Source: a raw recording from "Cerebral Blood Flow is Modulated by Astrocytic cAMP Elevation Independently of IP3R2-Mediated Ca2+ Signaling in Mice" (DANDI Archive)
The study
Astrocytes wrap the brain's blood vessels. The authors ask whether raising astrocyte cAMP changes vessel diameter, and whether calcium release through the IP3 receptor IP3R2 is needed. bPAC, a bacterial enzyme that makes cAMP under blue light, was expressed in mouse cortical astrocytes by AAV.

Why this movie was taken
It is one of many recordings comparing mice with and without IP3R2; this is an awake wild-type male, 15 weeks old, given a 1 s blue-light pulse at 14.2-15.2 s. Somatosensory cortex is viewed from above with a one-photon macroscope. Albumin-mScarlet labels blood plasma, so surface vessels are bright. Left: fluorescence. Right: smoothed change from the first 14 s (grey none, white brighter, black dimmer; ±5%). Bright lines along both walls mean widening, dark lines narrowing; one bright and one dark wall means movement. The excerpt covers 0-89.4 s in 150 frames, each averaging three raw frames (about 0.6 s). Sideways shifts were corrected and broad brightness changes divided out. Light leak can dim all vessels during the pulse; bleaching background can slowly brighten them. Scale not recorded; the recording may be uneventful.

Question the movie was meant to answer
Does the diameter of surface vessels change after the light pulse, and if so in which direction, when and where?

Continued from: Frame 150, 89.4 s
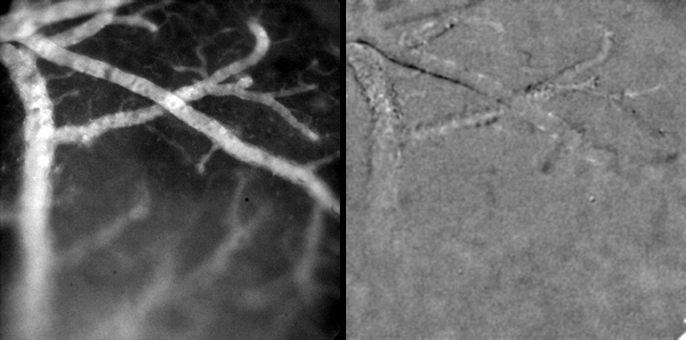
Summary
Arterial smooth muscle sets surface-vessel calibre, and astrocytes beside it can alter its tone. Astrocytes, cAMP and muscle calcium are not visible here; only the plasma column is. The presumed artery crossing the vein-like side branch was never steady. Before light it widened by 6-7% at 1.2 s, then settled about 2% below its 14 s average. As the 14.2-15.2 s pulse ended it widened abruptly, from 2-3% narrow to 4% wide by 16.2 s, and stayed raised until 21 s with a second peak of 5% at 20.4 s. It widened most at 28.8 s, by 13%, and recovered by 31.8 s. It then stayed 2-3% narrow until about 52 s, close to its pre-light state, with brief contractions to 5%. Small swings of 2-4% followed, and a second 13% dilation at 85.2-85.8 s without light. An upper neighbour followed it throughout, so connected arteries probably share a relaxing drive or conduct relaxation. Trunk and side branch showed no matching dilation, as expected of more passive veins. The dilations at 1.2, 28.8 and 85 s each came with a small tissue jolt, so movement or arousal, not recorded, probably drove much of them.

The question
Partly. The artery and its branches did change diameter after light. They widened abruptly at 15.0-16.2 s along the visible length, stayed raised for about 6 s, and widened most at 26.4-29.4 s; the later narrowing was little deeper than before the pulse. Veins showed no dilation, only slow apparent narrowing of a few percent that drift or focus could explain. The step at the pulse was as steep as any in the recording, and several other recordings of this set, including one mouse without IP3R2, show arterial widening at the same moment, so it is probably linked to light. Whether astrocyte cAMP caused it is open: all these mice carry bPAC, and light reaching the eye, arousal or a direct light effect could do the same. The larger 28.8 s dilation is not specific to light, because an equal one came at 85-86 s. Nothing sustained followed the pulse. Repeated trials and no-light or no-bPAC controls are needed.

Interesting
1. The short offshoot tends to widen and narrow slightly before the artery, within one 0.6 s frame, while the upper neighbour and downstream artery show no lead. Dilation and constriction may spread from small branches to the parent artery, as retrograde dilation does in awake mice (PMC7481125). Confidence is moderate for the lead, low for its cause, because focus could affect a diving branch; fast two-photon diameter measurements at several points would test it.

2. The artery's leading wall changes sides near the same cross-bar during narrowing (33.6, 45.0 s) and dilation (28.8, 85.2 s), and tissue on one side shifts in proportion to its width. Uneven tethering may make the artery push its more yielding side. The pattern is fairly certain, its cause is not; cross-sectional imaging with tissue landmarks would test it.

3. Artery, branches and neighbour share a quick rhythm of about 2.5 s, clearest at 32-77 s and much weaker in veins. It may be fast tone cycling, or breathing or heartbeat undersampled by the camera. Confidence is low on the cause; faster imaging with breathing and pulse recorded would separate these.

